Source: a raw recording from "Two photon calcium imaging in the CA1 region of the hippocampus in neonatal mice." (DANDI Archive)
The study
The authors image hippocampal CA1 by two-photon microscopy in awake, head-fixed mouse pups aged 5 to 12 days while recording their spontaneous movements. It is one recording of many, collected to relate pyramidal cell and interneuron activity to the pup's own movements across age.

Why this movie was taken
It samples spontaneous activity in the CA1 pyramidal cell layer; nobody chose it for what it shows. Grey is GCaMP6s, virally expressed in pyramidal cells and interneurons; brightening reports calcium rises. The tdTomato channel marking interneurons is not shown, so the cell types cannot be told apart by label. One panel, one imaging plane, 1 µm per pixel (nominal), about 370 x 382 µm. The clip is an excerpt (raw frames 2825-3331 of 12500), 0 to 59.43 s, 169 frames about 0.35 s apart, each averaging 3 raw frames. No stimulus was given. Recorded movements: complex movements 1.9-7.2 and 42.5-49.8 s; startles 15.4 and 32.3-33.7 s; twitches 7.9-9.5, 17.7-19.4, 21.1-22.2 and 54.5 s. Motion was corrected by the authors, but body movements can still shift the focal plane. Contrast is fixed; bleaching is uncorrected; orientation may be rotated or mirrored.

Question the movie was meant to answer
How does calcium activity in CA1 vary over time and across the field, and does it bear any relation to the pup's movements?

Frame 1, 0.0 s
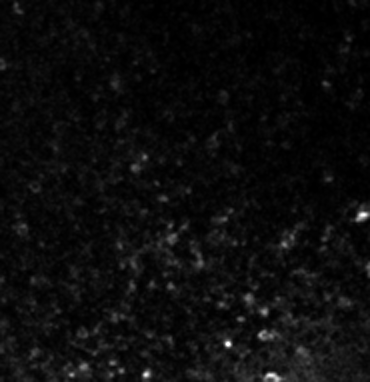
The CA1 network is in a quiet state as the clip opens, 1.9 s before the first recorded movement: most cell bodies sit near the darkness of the surrounding neuropil, so few neurons hold raised calcium. The tissue is the pyramidal layer of a week-old pup, where packed excitatory pyramidal cells are mixed with, and contacted by, scattered GABAergic interneurons. When a neuron fires, calcium enters through voltage-gated channels and GCaMP6s brightens, then decays over a second or so, so bursts are seen better than single spikes.

In other work on pups this age, twitches and startles send sensory feedback through the cortex to CA1 and trigger synchronous bursts, while GABAergic inhibition of cell bodies is still maturing. The recording asks whether these cells fire together after movements, or fall silent.

A few somata show a bright rim around a dark centre, as expected when the sensor is kept out of the nucleus. A few compact spots are much brighter; one frame cannot say whether these cells are active, express more sensor or are unhealthy. Signal is richer on one side of the field, probably because the plane cuts the curved layer obliquely or expression is uneven, rather than because activity is regional.

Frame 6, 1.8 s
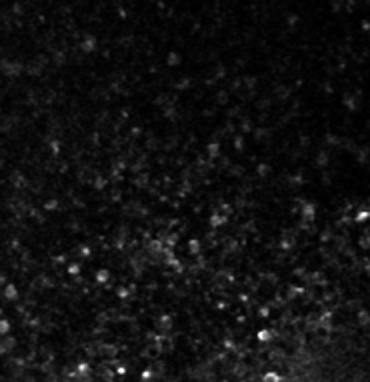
CA1 moves from isolated firing to a loose recruitment of many neurons, and this begins before the recorded movement at 1.9 s. First, one soma fires alone: its dim rim fills to a very bright disc by 0.4 s, then fades over more than a second, as expected for GCaMP6s after a burst of spikes. Its near neighbours do not follow, so this burst did not spread locally.

From about 1.1 to 1.8 s, scattered somata brighten in successive frames, including a loose group on the opposite side of the field, and the neuropil between cells lifts slightly. This staggered rise suggests a shared input arriving over several hundred milliseconds, probably from CA3 or entorhinal axons. Feedback from the coming movement cannot explain its start, although smaller undetected movements might. The persistently bright rim and edge cells keep their shape and place, which argues against a focal shift. Their steadiness fits high sensor content or lasting calcium elevation better than brief firing.

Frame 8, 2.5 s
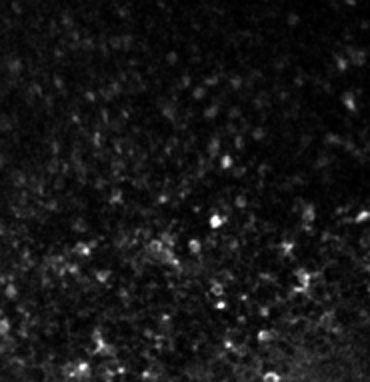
As the complex movement begins (from 1.9 s), CA1 swells into a broad recruitment: cell bodies with raised calcium go from about 80 at 1.8 s to about 135 by 2.5 s, in the sparse half as well as the bright one. This continues the rise that started before the movement, so the movement did not start it, though new sensory feedback could be adding to it. The neuropil lifts too, as expected if many axons and dendrites are active together. The spread over several frames makes it a surge building across the layer rather than one synchronous volley.

A mid-field soma, already faintly raised at 1.8 s, brightens slightly by 2.1 s and is intensely bright by 2.5 s, while the small structure touching it barely changes. This is probably a spike burst in that one cell, whose calcium began rising before or around movement onset.

Several structures gain branched outlines or a clear rim around a dark nucleus, and some cells in the sparse half are stretched. The branches could be proximal dendrites filling with calcium, perhaps in interneurons, but slight tissue motion could also contribute. The bright rim cell at the border stays in place, so motion is too small to explain the general brightening.

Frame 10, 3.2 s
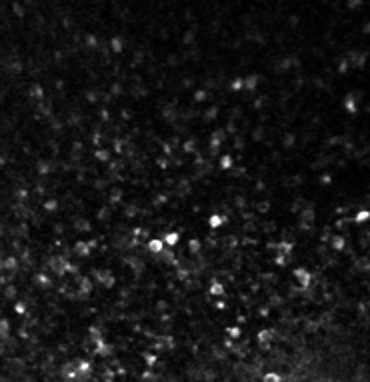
About a second into the complex movement, CA1 reaches its highest level of recruitment so far: roughly 145 cell bodies hold raised calcium at 2.8 s, about a third of those that can be made out, and the level then holds to 3.2 s. Both halves of the layer take part, so this is a layer-wide surge, although its cells joined over about 1.5 s rather than together. Its timing allows movement feedback to have amplified a rise that was already under way.

Single cells show how it builds. Two neighbouring somata rise together: one is a dim ring at 2.5 s and the other barely visible, both are brighter by 2.8 s, and both are intense by 3.2 s. A stepwise rise over about 0.7 s fits continuing spikes whose calcium adds up faster than it is cleared. Shared input could explain the pairing, but so could chance, since the cell just beside them dims slightly. The mid-field soma that fired by 2.5 s stays bright, suggesting prolonged firing or slow calcium clearance.

The border rim cell still holds its place, which favours calcium for the general rise. The branched structures change outline, and one now looks more like a rounded soma, so a slight focal shift there remains likely.

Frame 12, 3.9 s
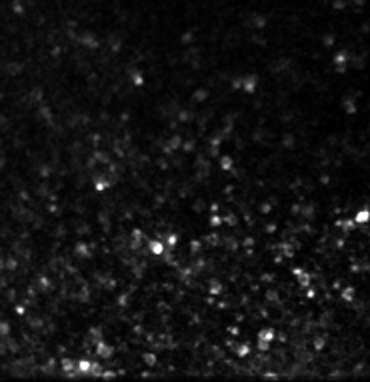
CA1 starts to come down from its surge, with cell bodies showing raised calcium falling from about 140 at 3.2 s to about 105 by 3.9 s, but the imaged tissue probably shifts at the same time, so much of this turnover cannot be read as firing or its end. Compact somata and rims appear in some places while others vanish, and the diffuse neuropil in the brighter half loses its haze. The rim cell at the field border, still whole at 3.2 s, fades at 3.5 s and is a sliver beside a newly blank strip by 3.9 s, so its earlier steadiness no longer vouches for the tissue being still.

Some changes still look like calcium. The mid-field soma dims stepwise from 3.2 s in nearly the same place, fitting clearance after its burst. Of the neighbouring pair, one soma stays intense while the other fades, so their firing or calcium clearance probably differs despite their joint rise.

Three separate small somata, faint or blurred at 3.5 s, are bright by 3.9 s. They could be newly firing, perhaps helped by movement feedback, or simply entering focus; persistence and decay after the plane settles would help tell.

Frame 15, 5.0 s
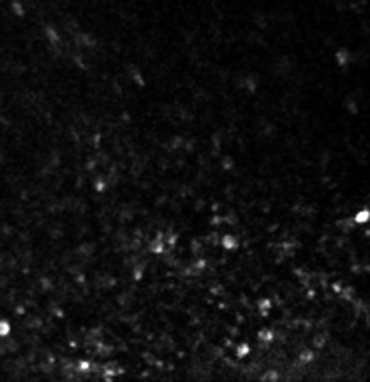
CA1 keeps recruiting single neurons during the complex movement while most visible cells fade, so this is turnover rather than a network burst. The clearest recruit is a mid-field soma, barely visible at 3.9 s but bright by 4.2 s and still bright at 5.0 s. Its surroundings do not brighten with it, so a calcium rise from spiking is likelier than focus alone. Another soma below it appears over the same step and persists, and one at the field edge climbs later, becoming intense by 5.0 s. These staggered onsets allow movement feedback to contribute but show no shared trigger.

An intense soma near the first recruit fades stepwise over about a second, as calcium clearance would predict. The three small somata dim too, but so do the neuropil and many other cells, so focus loss may explain part of it. In the sparse half, compact somata give way to similarly slanted streaks, probably from tissue displacement or processes entering the plane. The widespread fading therefore cannot be taken as inhibition.

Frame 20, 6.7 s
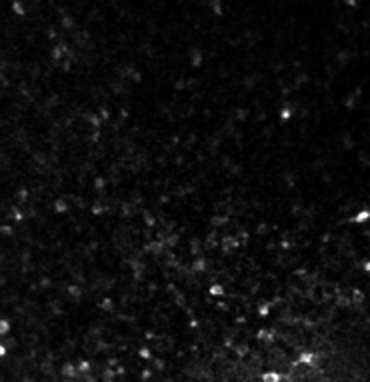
Late in the complex movement, CA1 still recruits cells one at a time. The clearest burst is in a mid-layer soma that is dim at 5.0 s, a bright rim by 5.3 s, intense at 5.7-6.0 s, then fading back to a rim by 6.7 s. Its fast rise and slower fall in one place, without matching changes in its neighbours, fit a spike burst followed by calcium clearance better than a focal shift.

A soma at the field margin brightens over the same steps and shows several tapering processes, strongest around 5.7-6.0 s. This multipolar shape suggests an interneuron, but without tdTomato that is a guess, and tissue movement could have exposed the processes. Much later, a lone soma in the sparse half lights up between 6.0 and 6.4 s.

The earlier mid-field recruit fades over more than a second, while the intense edge cell stays bright, suggesting continued firing or high baseline signal. Changing streaks in the sparse half suggest that the plane has not fully settled.

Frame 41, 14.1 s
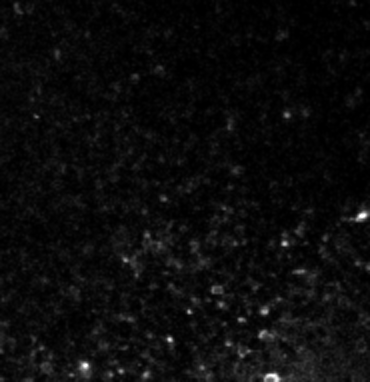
CA1 falls back toward quiet after the complex movement ends at 7.2 s, apart from a few strong single-cell bursts. The largest is in the rim cell at the field border. It is still a plain ring at 7.4 s and within one frame, at about 7.8 s, its soma fills and nearby processes light up. That is too close to the first scored twitch (7.9 s) to say which came first. It stays full for about two seconds, then loses the processes and dims gradually over some four seconds, back to its earlier ring by 14.1 s. Neighbouring cells hold their shape and place, so calcium flooding the soma and dendrites during prolonged firing fits better than a focal shift. The return to the same ring suggests that the ring is this cell's resting signal, perhaps from high sensor content, with the burst added on top.

Most visible somata and neuropil dim by 9.2 s, and the lone soma in the sparse half fades within about a second, as calcium clearance predicts. Reduced drive or maturing inhibition could explain the lull, but fluorescence cannot separate them.

After the twitches, a few scattered somata brighten at 10.6 s and a different few at 11.7 s, mostly dimming by 12.7 s. This is sparse turnover without any scored movement, so it is probably internally driven.

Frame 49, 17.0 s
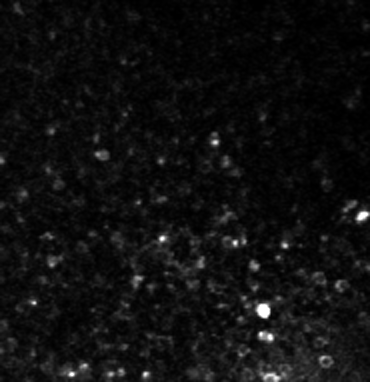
CA1 leaves its lull in two steps, one before the startle at 15.4 s and one after it. Between 14.1 and 14.5 s a few tens of somata brighten, most of them in the brighter half, including a small mid-layer soma that peaks around 14.9 s and then fades. No movement is scored then, so this first step is probably internally driven. It is already easing by 15.2 s.

The second step follows the startle. Little is added at 15.6 s beyond two small somata near the field border; active cells then go from about 25 to more than 40 by 15.9 s and about 50 by 16.3-17.0 s, with somata and rims visible across much of the field, including the sparser half. A lag of about half a second allows sensory feedback from the startle to contribute, but the layer had already begun to rise by itself.

The strongest burst is in a soma that widens at 15.2 s, too close to the startle to order the two. It stays modest until 16.3 s, is intense by 16.6 s and fills completely by 17.0 s, so its main firing probably comes after the startle. The next twitch (17.7 s) has not yet occurred. Several persistent bright cells hold their places, which argues against a large displacement, although some new rims may have entered focus.

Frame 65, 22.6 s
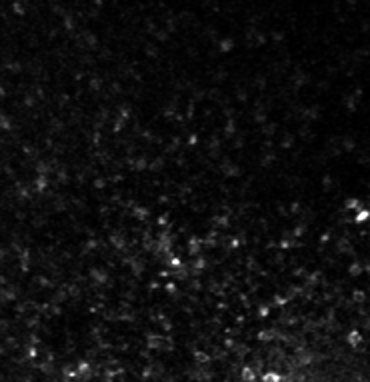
CA1 quiets after its post-startle recruitment, then recruits again around the second twitch period. A few somata, including three below and beside the strongest cell, brighten by 18.0 s, just after the twitches begin at 17.7 s. Most visible cells dim by 18.7-19.8 s, so these twitches bring no layer-wide burst.

The strongest soma peaks near 17.3 s, then fades steadily, losing about half of its rise in roughly two and a half seconds, and is close to its earlier level by 22.6 s. A smooth fall like this fits calcium clearance after a large burst, without needing continued firing. A soma in the sparser half dims and brightens again by 19.8 s, probably a second burst.

Two small somata, with about a dozen fainter cells, are bright by 20.9 s, before the next twitches (21.1-22.2 s), so those movements did not start the rise. It then builds to about 50 cells by 22.6 s, as large as the recruitment after the startle: those two somata have dimmed while a mid-layer cluster and scattered sparse-half somata brighten. Persistent cells hold position, making calcium likelier than displacement. Twitch feedback could contribute, as could internally driven input.

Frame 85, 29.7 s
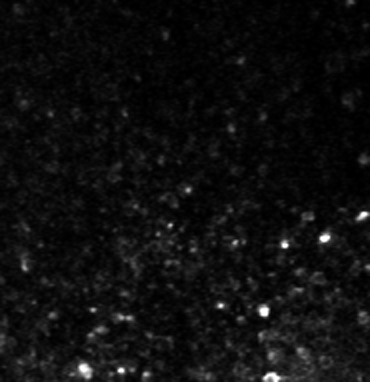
CA1 sinks into its deepest lull so far after the twitches end at 22.2 s, then recruits scattered neurons together with no scored movement. The mid-layer cluster fades by 25.1 s, as expected if its calcium is clearing. Single somata still fire in turn: one in the sparser half is brightest at 23.7 s, another near the cluster at 25.1 s, and both then dim. By 27.2-28.7 s few cells stand out, fitting weak excitatory drive, though inhibition could also contribute.

Between 28.7 and 29.7 s, several separated somata brighten strongly, including two that had stayed modestly raised throughout the lull and one that was barely visible. Others across the field rise more weakly. The rim cell and edge soma hold shape and place, favouring calcium over refocusing. Shared input, perhaps from CA3 or entorhinal axons, could explain the near-coincidence. The next startle (32.3 s) is over two seconds away, so feedback from it cannot be the trigger, which weakens the case that movement caused the similar recruitment after 15.4 s.

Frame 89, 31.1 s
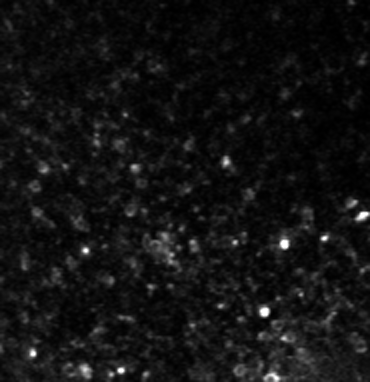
CA1 recruitment doubles without any scored movement, more than a second before the startle at 32.3 s: cell bodies with raised calcium go from about 43 at 29.7 s to about 86 by 31.1 s. It also spreads. The first responders were mostly in the brighter half, but nearly half of the new ones are in the sparse half. Cells join in turn: a soma near the field border appears by 30.4 s and is intense by 30.8 s, several rims and somata follow by 30.8 s, and more fill by 31.1 s, including one in mid-field. Most are weaker than the first responders, so they probably fired fewer spikes.

A mid-layer patch of touching, ring-shaped somata rises together between 30.4 and 30.8 s. Common input to neighbours is a likely cause; gap-junction coupling or lit neuropil are alternatives.

One of the two strongest responders from 29.7 s fades steadily while its neighbour brightens and stays full, so firing probably continues only in the second. The intense edge somata hold position, favouring calcium over refocusing. The gradual spread suggests internally driven input lasting over a second, rather than one brief network burst.

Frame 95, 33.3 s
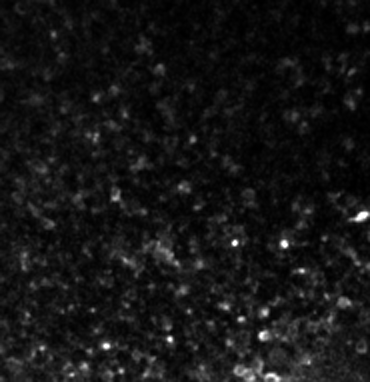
CA1 eases, then surges again once the startle begins (32.3 s). Activity left over from the earlier build-up drifts down to about 73 cell bodies by 32.5 s, with many responders dimming while one intense soma stays full and another shrinks. From 32.9 s recruitment quickens, reaching about 118 by 33.3 s, in both halves of the layer. This is a broad surge 0.6 to 1 s after startle onset, so sensory feedback could be driving it, on top of internal activity that never fully stopped.

Single cells straddle the onset. One small soma appears faintly at 31.8 s and is bright by 32.2 s, so the startle did not start it. Another, slightly raised by 32.2 s, peaks at 32.5 s. A nearby larger soma climbs to intensity by 32.9 s, a small mid-layer soma brightens strongly at 32.9-33.3 s, and two more light up only at 33.3 s. The ring-shaped soma in the mid-layer patch peaks near 31.5 s, then fades, though the patch stays raised.

The border rim cell and edge soma hold position, arguing against a large displacement, but a slight focal shift could bring in some new compact cells, and the process now visible on the edge soma.

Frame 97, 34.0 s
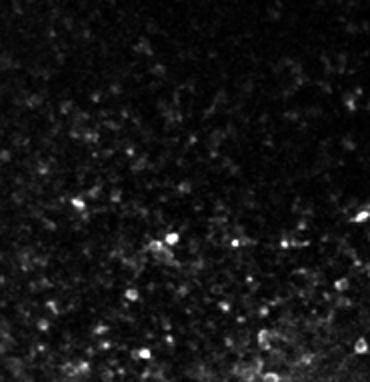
CA1 peaks at 33.6 s, as the startle period (32.3-33.7 s) ends, with about 125 cell bodies holding raised calcium, and begins to fall by 34.0 s. Both halves take part in the peak, the brighter half more strongly, so this is a layer-wide surge built from staggered onsets. Most of it had joined by 33.3 s; the cells added now are fewer but often brighter, as expected if calcium accumulates over spike trains. A soma touching the mid-layer patch is not distinguishable at 33.3 s, moderately bright by 33.6 s and intense by 34.0 s. A faint soma farther across the layer follows the same course. Another near the field border is already intense at 33.6 s, while several small ones join only at 34.0 s.

The peak's lag of just over a second from startle onset allows sensory feedback to contribute, but activity building before the movement remains an alternative.

Some earlier responders fade, including one soma that shrinks to a rim, and the sparse half dims at 34.0 s. The persistent bright cells hold position, making calcium likelier than displacement, although the process beside one of them could be a dendrite filling or entering focus.

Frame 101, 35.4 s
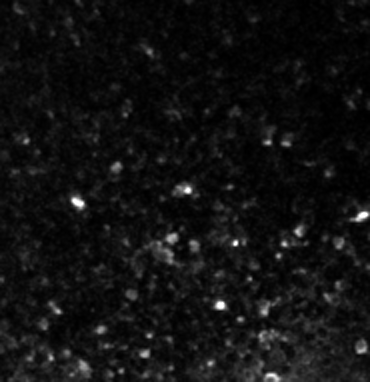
CA1 runs down from its startle-period peak while a few new neurons still join, in the 1.7 s after that period ended (33.7 s). Cell bodies with raised calcium drop from about 110 at 34.0 s to under 70 by 35.4 s. The soma touching the mid-layer patch stays intense to 34.7 s, then dims. Two others, one near the field border, fade stepwise from 34.0 s, consistent with calcium clearance after firing stops.

Recruitment continues at a lower rate. A faint mid-field soma becomes intense by 34.7 s, and a dimmer cell against it emerges by 35.0 s, while a small soma below climbs over the same steps and stays full. In the sparse half, where most cells are fading, one soma strengthens from 34.3 s and its neighbour appears only at 35.4 s, as does a cell beside the patch.

Such late, uncoordinated onsets fit residual network drive better than a direct sensory response, though prolonged feedback remains possible. The steady edge cells make a large displacement unlikely, so most changes probably reflect calcium.

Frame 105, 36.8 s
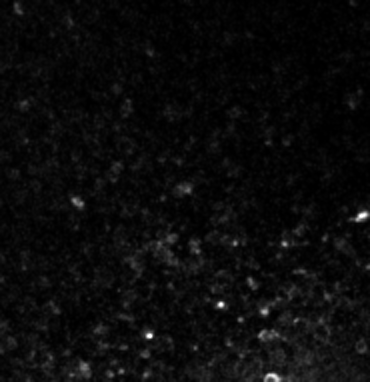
CA1 drops back toward quiet, roughly two to three seconds after the startle period ended (33.7 s), as recruitment nearly stops and calcium clears from cells that had been active. Somata on both sides of the layer fade stepwise over about 1.4 s, including the pair in the sparse half, the mid-field soma with the cell against it, and the ring-shaped cells of the mid-layer patch. That shared, gradual course fits GCaMP6s decay once firing stops, and the neuropil also dims. The border rim cell and edge soma keep their shape and place, so defocus is unlikely.

A few cells depart from the trend. One small soma, faint at 35.4 s, is intense by 35.7 s and still bright at 36.8 s, without its neighbours following. A second, weaker recruit also emerges by 35.7 s, then fades only slightly.

Waning excitatory drive probably explains the lull. GABAergic inhibition could contribute, but cannot be told apart here. With no scored movement since 33.7 s, this is at least consistent with recruitment having outlasted the startle and then run down.

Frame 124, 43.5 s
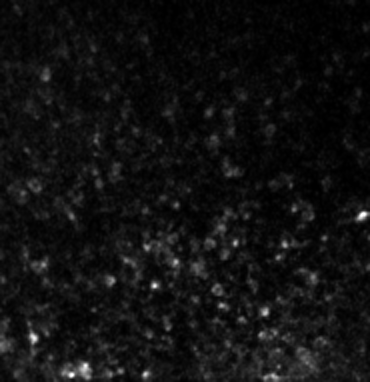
CA1 stays in its lull for about five seconds, then recruits neurons across the layer as the second complex movement begins (42.5 s). The two small bright somata from 36.8 s fade by 37.9 s. One mid-layer soma bursts alone by 38.9 s and is dim by 40.3 s, a course that fits spiking followed by calcium clearance.

Recruitment starts before the scored movement: a small mid-layer soma is raised at 41.4 s, intense at 42.5 s and dimmer by 43.5 s, and a border cell rises over the same steps, then is joined by a neighbour. By 43.5 s many more somata and rims appear, including in the sparse half. Movement feedback could have amplified activity that was already building, as could continuing internal drive.

Focus is a concern again: the border rim cell flattens, and a soma with processes above and below it appears nearby. The edge soma holds its place, so displacement is probably small, but some weak new rims may simply have entered the plane.

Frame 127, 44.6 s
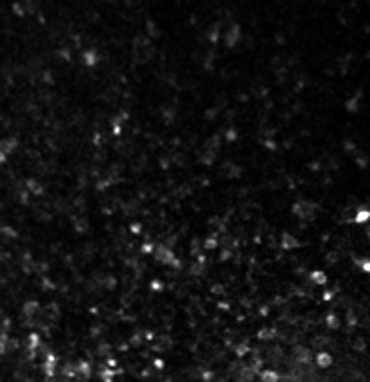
About one to two seconds into the second complex movement (from 42.5 s), CA1 reaches the top of its recruitment: cell bodies with raised calcium go from about 66 at 43.5 s to about 90 at 44.2-44.6 s, in both halves of the layer. It had been building since before the movement, so feedback could have enlarged it but did not start it. A likely change of imaging plane makes the count uncertain.

Some courses look like bursts. A ring-shaped soma strengthens stepwise, from a dim patch at 43.5 s to an intense rim by 44.2 s, as expected if calcium accumulates over a spike train. A small soma beside it, not distinguishable at 43.9 s, is intense at 44.2 s, as is another at the field margin with a process attached. A round soma at 43.9-44.2 s and an elongated one peak, then dim by 44.6 s.

New blurred somata also appear in the sparse half, which is displaced by two or three micrometres at 44.2 s, while several rims fade. A blank strip briefly opens at the field border at 43.9 s, so my earlier reading of a small displacement now looks too confident: the edge soma keeps its place but broadens, which could be calcium or defocus. Abrupt appearances are therefore weaker evidence of firing.

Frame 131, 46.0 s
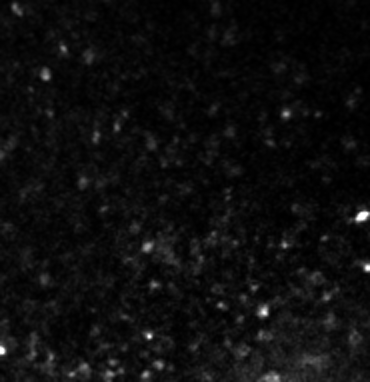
CA1 quiets over most of the layer while the complex movement is still under way (42.5-49.8 s), so continued movement alone does not keep the network recruited. Many somata dim stepwise over 1.4 s, including the ring-shaped soma and its small neighbour that were intense at 44.2 s. This gradual course fits calcium clearance after firing stops, from waning drive or inhibition.

A few cells run against the trend. A small mid-layer soma jumps in brightness by 44.9 s and stays intense to 45.6 s before easing. Another, faint at 44.6 s, climbs steadily to become one of the brightest by 46.0 s, as expected from continuing spikes. In the sparse half, two separated somata emerge by 45.6 s and strengthen by 46.0 s. These scattered onsets, two to three seconds into the movement, show no common trigger.

The edge soma stays intense in place, but one rim near the field border dissolves into haze, so local defocus probably adds to some of the fading.

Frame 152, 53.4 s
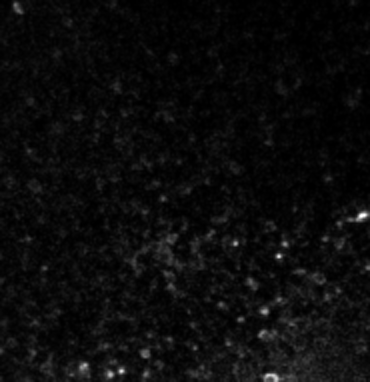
CA1 sinks into a lull during the second complex movement and stays there after it ends at 49.8 s, so movement does not reliably keep the layer recruited. Most sparse-half somata are gone by 47.4 s; one lingers to 49.5 s. Calcium clearance probably explains much of this, but the border rim cell regains its ring by 47.4 s, so some somata may have left the plane.

Single cells still burst. A ring-shaped soma in the brighter half is dim at 47.4 s, fills intensely by 48.5 s, and returns to a ring by 52.4 s, as expected when calcium floods the cell and then clears. A small soma brightens by 49.5 s and stays partly raised, while another near the border peaks at 52.4 s. The border rim cell itself brightens at 50.2-50.9 s, partly fills and shows a lateral process, then returns to its ring by 52.4 s. The tissue is steady then, so this looks like a smaller burst in that cell. Several neighbours rise together at 50.9 s and fade by 52.4 s; shared input or movement feedback could contribute.

By 52.4 s only a handful of cells stay raised. At 53.4 s recruitment resumes weakly, with another small soma bright before the scored twitch at 54.5 s, so that twitch did not start it.

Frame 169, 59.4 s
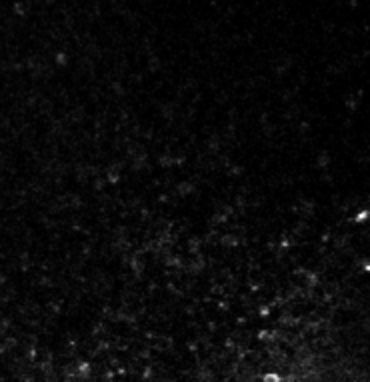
CA1 builds a small recruitment before the twitch at 54.5 s and is not visibly lifted further by it. Between 53.4 and 54.1 s, cell bodies with raised calcium go from about 16 to 27, mostly in the brighter half, and the number then stays near 25 through the twitch to 55.5 s. Internally driven input is therefore the likelier starter, though an unscored movement could be involved.

The cells do turn over. They smear into slanted streaks at 54.5 s, so the tissue probably shifts and the loss of two small bright somata there need not be calcium clearance. By 55.5 s, with structures sharp again, a cluster of neighbours is bright: an elongated soma already raised at 54.5 s, a ring-shaped cell and two small ones. They fade by 56.6 s, as expected after a brief burst. Twitch feedback could contribute to this cluster, as could shared internal input or refocusing.

Around 58.4 s, nearly four seconds after the twitch, separate somata brighten, including an intense one at the field margin and two near the border. Most dim by 59.4 s, while the margin cell stays bright and a sparse-half soma appears. Across this clip, the largest surges coincide with complex movements or a startle, yet each began beforehand and smaller ones come without movement. A minute is too short to say how far movement drives them.

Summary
CA1 in this week-old pup works as a network that alternates between lulls, with a handful of active neurons, and surges that build over one to two seconds. Scattered neurons fire bursts, GCaMP6s brightens as calcium enters, and the signal fades over a second or more as calcium is cleared. Excitatory input, probably from CA3 and entorhinal axons, and still-maturing GABAergic inhibition are likely to set how many cells join, but neither was measured. Recruitment began at 1.1 s, before the first complex movement (1.9-7.2 s), and peaked at 2.8 s with about a third of the detectable cell bodies raised, in both halves of the field. After a lull, a small rise at 14.1-14.9 s preceded the startle at 15.4 s and a larger one followed it (15.9-17.3 s). Another reached similar size at 22.6-23.0 s. The lull of 24.4-28.7 s ended in recruitment without scored movement (29.0-31.1 s), which grew again during the 32.3-33.7 s startle, peaked at 33.6 s and ran down by 36.8 s. Cells rose from 42.1 s, peaked at 44.2 s and quieted while the pup was still moving. Small groups appeared at 53.4-55.5 and 58.4 s. No surge was a single synchronous volley, and none involved all cells.

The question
The movie answers this partly. Variation over time and space is clear: recruitment alternates with lulls, and most strong events lie in one half of the layer, perhaps because of plane or expression, although the large surges reach both halves. There is also a relation to movement in this clip: the three highest peaks (2.8, 33.6, 44.2 s) fall 0.9-1.7 s after the onset of a complex movement or startle, and about twice as many cells are active during those movements as outside them. But each rise had begun before the scored movement (1.1, 29.0, 42.1 s), activity fell while movement continued (46.0-49.5 s), and the twitches at 7.9-9.5, 17.7-19.4 and 54.5 s brought no clear added surge. So movement may amplify surges that it does not start, or a common state may drive both. In neonatal rats, somatosensory stimulation can evoke hippocampal sharp waves, which also occur without movement (PMC10217913). Tissue displacement at 3.9, 43.9 and 54.5 s confounds movement periods, but the border cells are steady at the 2.8 and 33.6 s peaks. Bleaching is slight, since quiet frames darken by only about a tenth after the first lull. A few surges in one minute cannot establish a cause.

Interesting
1. Recruitment builds over one to two seconds without scored movement (29.0-31.1 s), surges again after startle onset (32.9-33.6 s), then runs down (35.4-36.8 s). Internal drive could prime the network and sensory feedback amplify it, followed by depression or inhibition. I am fairly sure of the stagger, unsure of the cause. Onset times measured across the full recording, with CA3 or entorhinal inputs silenced and GABA-A receptors blocked in turn, would test this.

2. The border rim cell fills within one frame at 7.8 s, shows processes, stays full for about two seconds and decays to the same rim by 14.1 s, with a smaller event at 50.2-50.9 s. The surrounding cells hold still, so prolonged firing that loads dendrites with calcium is the best reading; it might be an interneuron, but that is a guess. Confidence is moderate for calcium, low for identity. The tdTomato channel would give identity, and volumetric imaging would exclude focus.

3. Touching ring-shaped somata in mid-layer rise together (30.4-30.8 s). Shared input or gap junctions could couple them, though contaminating neuropil is possible. Confidence is low. Distance-dependent correlations after neuropil subtraction, then gap-junction blockers, would test this.

